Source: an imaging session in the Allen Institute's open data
# When arousal falls, the top of visual cortex fires between the pictures

A mouse watched pictures flash for an hour with nothing to gain from them. At times it ran, at times it sat with a wide pupil, and at times its pupil narrowed, a sign of low arousal. Excitatory neurons less than a third of a millimetre apart in depth took these changes in very different ways. The deepest cells mainly changed their strength, answering a picture with about three times as many calcium events during running as at the lowest arousal. The most superficial cells changed their timing. At low arousal, those in primary visual cortex were more active late in the blank gap after a picture than during the picture itself.

A second surprise concerns the many cells that running seemed to switch off. Most of them also faded in the resting mouse whenever its eye turned toward the position it held during running.

## The circuit and the experiment

Primary visual cortex (V1) receives the retina's signals through the thalamus and passes them to higher areas, among them the lateromedial area (LM). In the textbook scheme, input arrives mainly in layer 4, rises to layers 2 and 3, and descends to layer 5, which sends output to the rest of the brain. Arousal acts on all of these stages. The pupil gives an outside view of it, because pupil size tracks the activity of noradrenaline and acetylcholine fibres in cortex (Reimer et al., 2016, Nature Communications).

This Allen Institute session followed 872 excitatory neurons in one 114-day-old male mouse, using the calcium indicator GCaMP6f. Of these, 633 lay in V1 and 239 in LM, at four depths in each area, all imaged about 11 times a second. The planes near 80 and 180 µm presumably sample layers 2 and 3, and those near 280 µm lie around layer 4. The planes near 360 µm hold larger cell bodies and may reach upper layer 5.

The mouse had been trained to lick when a repeating picture changed. On this day the lick spout was withdrawn, and the eight photographs were ones it had met in only one earlier session. Each flash lasted 250 ms and was followed by 500 ms of grey. The picture changed 355 times, and 180 flashes were left out. Five minutes of plain grey came before and after, and a short repeated film ended the session.

The mouse began running within two seconds of the first picture and ran for 94% of the next 11 minutes. After that it ran only 14% of the time, in short bouts. Below, "narrow pupil" and "wide pupil" mean the lowest and highest thirds of pupil size while the mouse was still; the diameter differed by 28% between them. Both states recurred throughout the later part of the hour, the wide pupil mostly in the wake of a run.

"Activity" means the rate of calcium events, which probably reflect bursts more than single spikes. Each cell is scaled to its own average, so that a few busy cells cannot dominate. Because the glow of surrounding fibres, the neuropil, can leak into a cell's signal, some results are also given for large transients that remain when that glow is fully removed.

## A sparse code that survives every state

Most cells, 682 of 872 or 78%, distinguished among the eight pictures. They did so with very little activity. The median cell produced 1.7 events a minute, and a typical selective cell answered only 6% of the flashes of its favourite picture. About 2.4% of the population was active after any one flash, against 1% when the flash was left out.

Together the cells were nevertheless dependable. Their events identified the picture on 89% of held-out single flashes when the pupil was narrow, 93% when it was wide and 98% during running, against a chance level of 12.5%. Better coding during running is known across mouse visual areas (Christensen and Pillow, 2022, Nature Communications). The probable reason for the robustness is redundancy: many unreliable cells share each preference, and a few of them fire each time. The changes described next therefore take place in a cortex that still registers what is on the screen.

## Superficial cells fill the gap when arousal falls

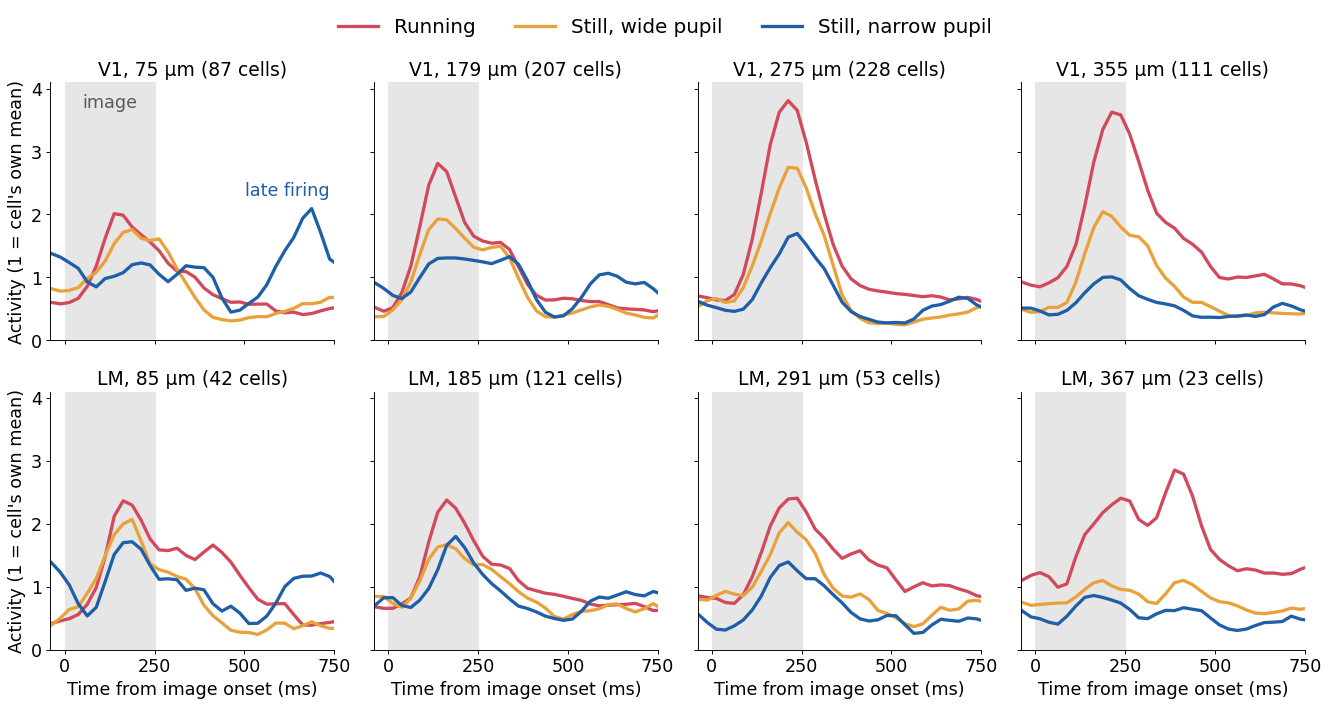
The figure follows each depth through one flash and the gap after it. In the still mouse, the response to a picture gave way to a lull about 450 to 500 ms after picture onset. With a wide pupil the superficial cells stayed low until the next flash. With a narrow pupil they broke out of the lull, and in V1 their activity peaked near 690 ms, more than 400 ms after the picture had gone.

Among the 129 cells at 75 to 85 µm, this late activity, from 600 to 800 ms, was 2.8 times greater with a narrow pupil than with a wide one (95% interval 2.2 to 3.4). It was greater in 98 of those cells and smaller in 27. The busiest V1 cell was among the exceptions, so the unscaled total of events rose less, 1.7-fold. The effect faded with depth. In V1 the ratios were 2.7, 1.9, 1.25 and 1.06 from top to bottom, and in LM they were 3.1, 1.3, 0.7 and 0.7.

At the top of V1 this reversed the usual relation to the stimulus. During running, late activity was 0.27 times the activity during the picture. With a narrow pupil it was 1.45 times. Superficial LM moved the same way without quite reversing. One LM cell was nearly a gauge of low arousal: it fired in 21% of gaps with a narrow pupil, 2% with a wide pupil and 0.3% during running.

The late firing belonged to the cell bodies, since large transients showed it too, at 3.7-fold. It followed all eight pictures, appeared in both halves of the session and remained 2.2-fold without the ten cells that showed it most. It was 1.9-fold when the first 20 seconds after each run were set aside. Brain motion was the same in the two pupil states. The two areas also tended to break out together. Late firing in superficial V1 and LM was correlated within the same gap (0.20) but not across neighbouring gaps (0.02).

Is this extra activity, or a return to normal? On a steady grey screen these cells ran at 1.7 times their average with a narrow pupil and 1.5 with a wide one. Late in the gap they reached 1.4 with a narrow pupil but only 0.5 with a wide one. The simplest reading is that each picture interrupts their spontaneous firing, and that the alert cortex keeps them quiet for longer. The grey-screen level itself wandered between about 1.1 and 2.3, however, so the late firing could also be a true rebound.

The mechanism is a guess. Visual stimuli can set off slow, 3 to 5 Hz swings of membrane potential in awake mouse V1 (Einstein et al., 2017, Journal of Neuroscience), and such rhythms have been tied to the loop between thalamus and cortex (Nestvogel and McCormick, 2022, Neuron). A lull followed by a shared burst could be one cycle of that process. No sharp rhythm stood out here, however, and the imaging was too slow to settle the matter.

## Running amplifies the deep cells

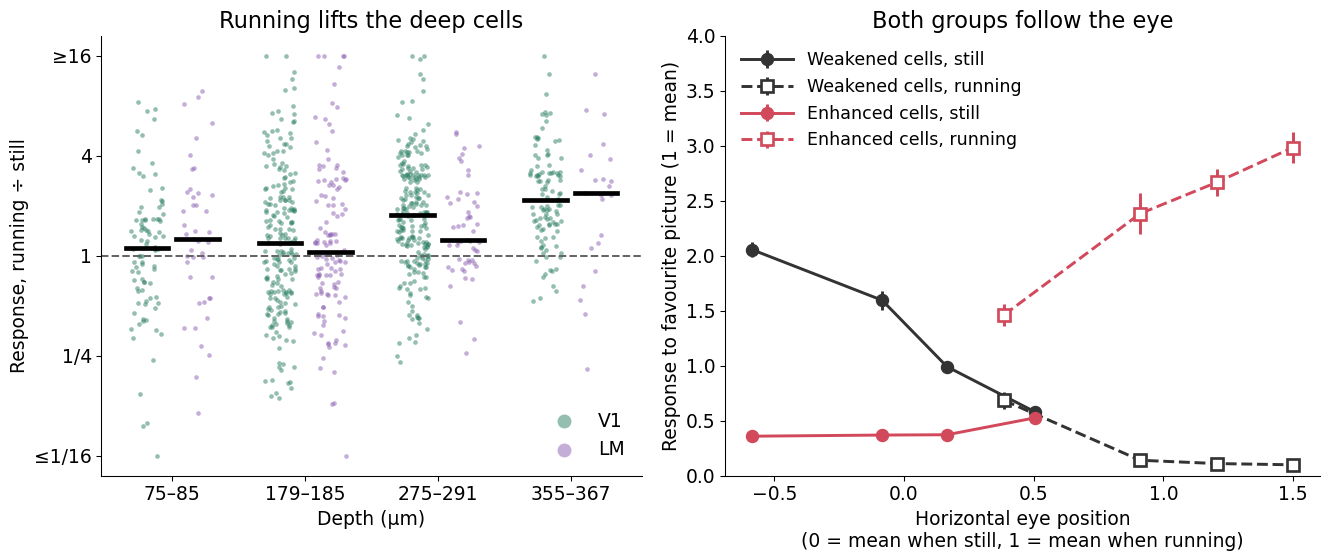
The left panel shows how running changed each cell's response to the pictures. In the two upper planes of each area the median cell barely changed, at 1.1 times its resting response. That median hides a split: 28% of these 457 cells more than doubled their response and 18% lost more than half of it. Near 280 µm the median gain was 1.7. Near 360 µm it was 2.4, with 60% of the 134 cells more than doubling and only 1% halving. The deepest plane had the largest gain in both areas.

The long opening run cannot explain this through novelty or slow drift. The deep gain was 2.0 in that run and 2.6 in the later bouts, and individual cells tended to be modulated alike in both periods (rank correlation 0.60). Large transients gave a steeper contrast, 3.9 in the deep cells against 1.1 in the upper ones, and average fluorescence at each cell's favourite picture a shallower one, about 1.8 against 1.3. In V1 the film produced a similar gradient, although in LM it did not.

The eye also moved with running, and this shaped the gradient. At matched eye positions, the mean gain was 1.6 in the upper planes and 2.6 near both 280 and 360 µm. The upper cells were therefore amplified too, and the main step lay between the upper and lower planes. That step was clear in V1 but small in LM, where the 23 deepest cells gained 1.7-fold and the upper ones 1.5-fold.

Part of the gain came with arousal alone. In the still mouse, the deep cells' response was 1.7 times greater with a wide pupil than a narrow one, compared with 1.1 to 1.2 in the upper planes. At similar pupil sizes, running added a further 1.6-fold in the deep cells and 1.2-fold above. Deep cells needed no picture to show the effect. On the grey screen, running raised their activity 1.9-fold while lowering that of the upper cells to 0.8.

A steady depolarising drive to deep cells, from the thalamus or from acetylcholine, would raise both their background firing and their responses. In the upper layers, added inhibition may partly offset such a drive. Running is known to recruit all three major classes of inhibitory neuron during visual stimulation (Pakan et al., 2016, eLife), but none of them was recorded here.

## Cells weakened by running follow the eye

Among the selective cells, 245 answered their favourite picture reliably more strongly during running and 102 reliably less, where chance would give about 17 of each. Only two of the weakened cells lay in the deepest planes. It would be natural to conclude that a movement signal inhibits a set of upper-layer neurons.

But when the mouse ran, its eye usually shifted horizontally in one direction. The eye also wandered along that axis in both states, which provides a test, shown in the right panel above. With the mouse still, the weakened cells lost their response step by step as the eye approached its running position. From the farthest to the nearest quarter of resting eye positions, their mean response fell from about 2.1 to 0.6 times its overall average, and 81% of the cells declined in this way. Their responses during running lay along the same curve. Overall, running cut their response to a fifth, but at matched eye positions they kept about 90% of it. Their baseline brightness changed by about 1% with running, which argues against their slipping out of focus.

Running also altered which pictures cells preferred. Among the more active cells, preferences measured twice at rest agreed with a correlation of 0.89, but rest and running agreed at only 0.58. Eye shifts at rest predicted part of that picture-by-picture change (median correlation 0.24, with chance reaching 0.11), whereas pupil size did not.

The likely mechanism is optical. Turning the eye slides each receptive field onto a different part of the photograph, and a selective cell can lose the feature that drove it. Much of the apparent suppression by running may therefore need no inhibition at all.

The enhanced cells followed the eye too, in the opposite direction. They stayed near 0.4 to 0.5 over the usual resting positions, but reached 1.2 on the few occasions when the resting eye came close to its running position. During running they climbed from 1.5 to 3.0 as the eye turned further. Matching eye position cut their gain from about sixfold to threefold. They probably combine a true amplification with a better view of their preferred feature.

## A sequence in layer 2/3, a single volley below

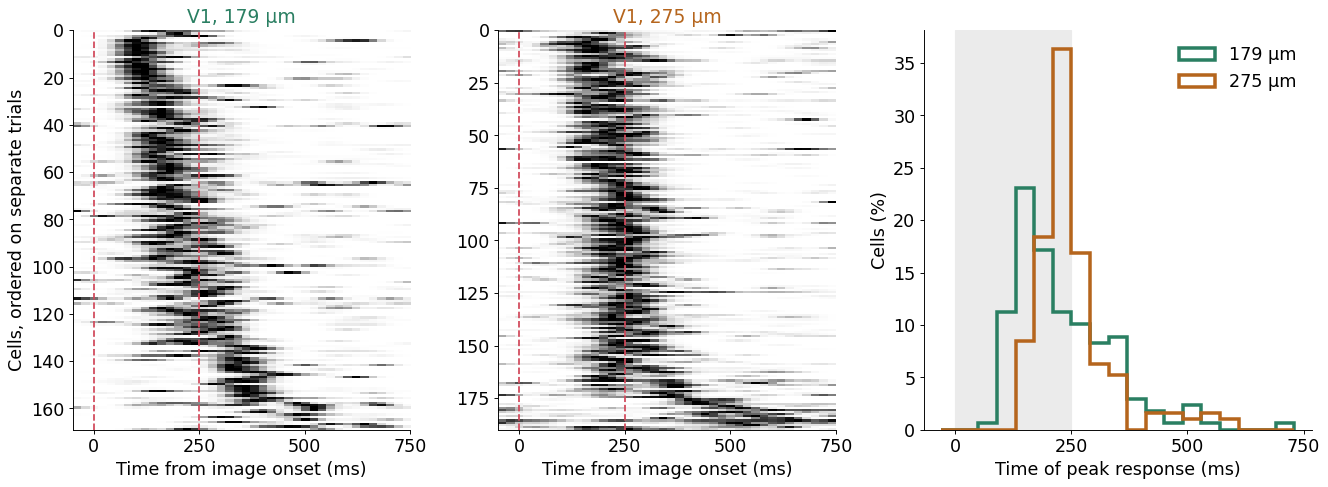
The two V1 planes in this figure were scanned at the same instant, so their timing can be compared directly. At 179 µm the selective cells, each answering its own favourite picture, formed a sequence. Some 35% peaked within 170 ms of picture onset, 38% between 170 and 290 ms, and 22% between 290 and 470 ms, after the picture had disappeared. At 275 µm the cells acted much more as one: only 9% peaked early, and 72% peaked in the middle window.

For a given picture, cells kept their places in the order. Across all planes, peak times from separate sets of trials had a rank correlation of 0.64 and typically differed by 40 ms. The order was not a fixed chain, since at 179 µm a cell's timing for its favourite picture only weakly predicted that for its second favourite (0.33).

The upper cells also led. Their responses reached half height at a median of 133 ms, against 166 ms at 275 µm, which is the reverse of the textbook order. The surrounding neuropil showed a smaller lead, about 20 ms. This should not be read as signals flowing backwards, because calcium reports accumulated firing and not the first spike. Some upper cells may fire an abrupt burst, while the cells below build up calcium through sustained firing.

LM placed more weight on the end of the picture. During running, its activity from 350 to 500 ms was 66% of its initial response, compared with 36% in V1. Among the 23 deepest LM cells, the second wave was as large as the first. Its timing suggests a response to the picture's disappearance.

## An omission lets suppressed cells keep firing

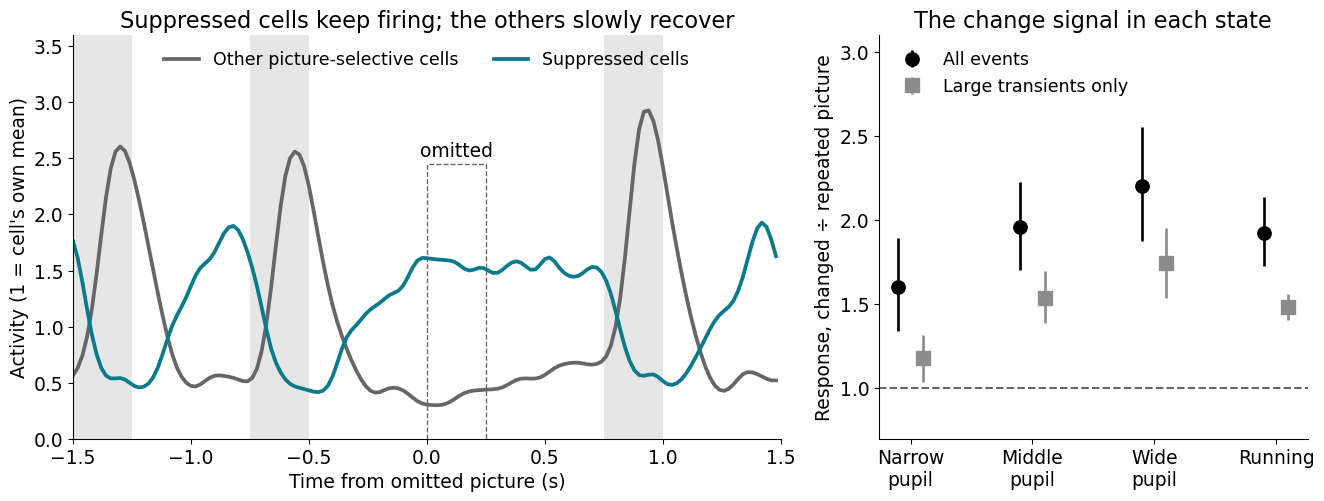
In 58 cells, 7% of the population and present in every plane, pictures reduced activity. During a flash these cells fell to 26% of their level just before it, then recovered through the gap. The suppression was repeatable: all 42 cells identified from half of the session were also suppressed in the other half.

The left panel shows what happened when a flash was left out. The suppressed cells simply carried on, at about 1.5 times their average both before and after the missing picture. They showed no step at the moment it was due. Only seven cells in the whole population were reliably more active during an omission than during the preceding flash cycle, and six of these were suppressed cells. The other selective cells crept upward through the long gap, from 0.3 to nearly 0.7 times their average, about their level on a steady grey screen.

What looks like a response to a missing picture is thus most simply explained as inhibition that failed to arrive, together with a slow return to resting activity. Electrical recordings in this task likewise found that visual cortical firing ramps through an omission without a distinct response (Nitzan and Buzsáki, 2025, Science Advances).

The suppressed cells repeated the division by depth. Of the 13 in the top planes, 11 were more active with a narrow pupil than a wide one. Of the 28 in the two lower planes, 20 were more active during running than at rest.

## A change stands out even without reward

A changed picture evoked 1.95 times the activity of a well-repeated one, or 1.5 times in large transients. The advantage was almost gone by the second flash (1.09) and absent by the third. Such a quick fall suggests adaptation specific to the picture, for instance depression of the synapses it has just used.

The contrast was present in every state, as the right panel shows. The ratio was 1.6 with a narrow pupil, 2.2 with a wide one and 1.9 during running. Large transients gave 1.2, 1.7 and 1.5. Arousal may therefore sharpen the change signal, but the evidence is modest. Judged by the pupil just before the flash, and against the repeats just before each change, the narrow and wide ratios for all events were 1.8 and 2.0, too close to tell apart.

The mouse itself still noticed the changes. During its opening run it slowed by 4.8 cm/s after a change, against 0.6 cm/s after a repeat. It slowed about as much after an omission, so this may be a reaction to any break in the sequence.

## What this session suggests

These are correlations from one mouse on one day, with one field of view at each depth. They cannot show whether the recent novelty of the pictures or the lack of reward was needed for any effect, and a narrow pupil does not prove drowsiness or inattention.

Within those limits, V1 showed a clear arrangement, which LM partly shared. Behavioural state mainly went with how strongly the deep cells answered a picture, and with whether the superficial cells stayed quiet once it had gone. Where the eye pointed accounted for much of what looked like suppression by running. If that holds in other animals, a visual cortex at low arousal still identifies what it sees, but answers more weakly in its deep layers and lets its own activity return sooner at the top.

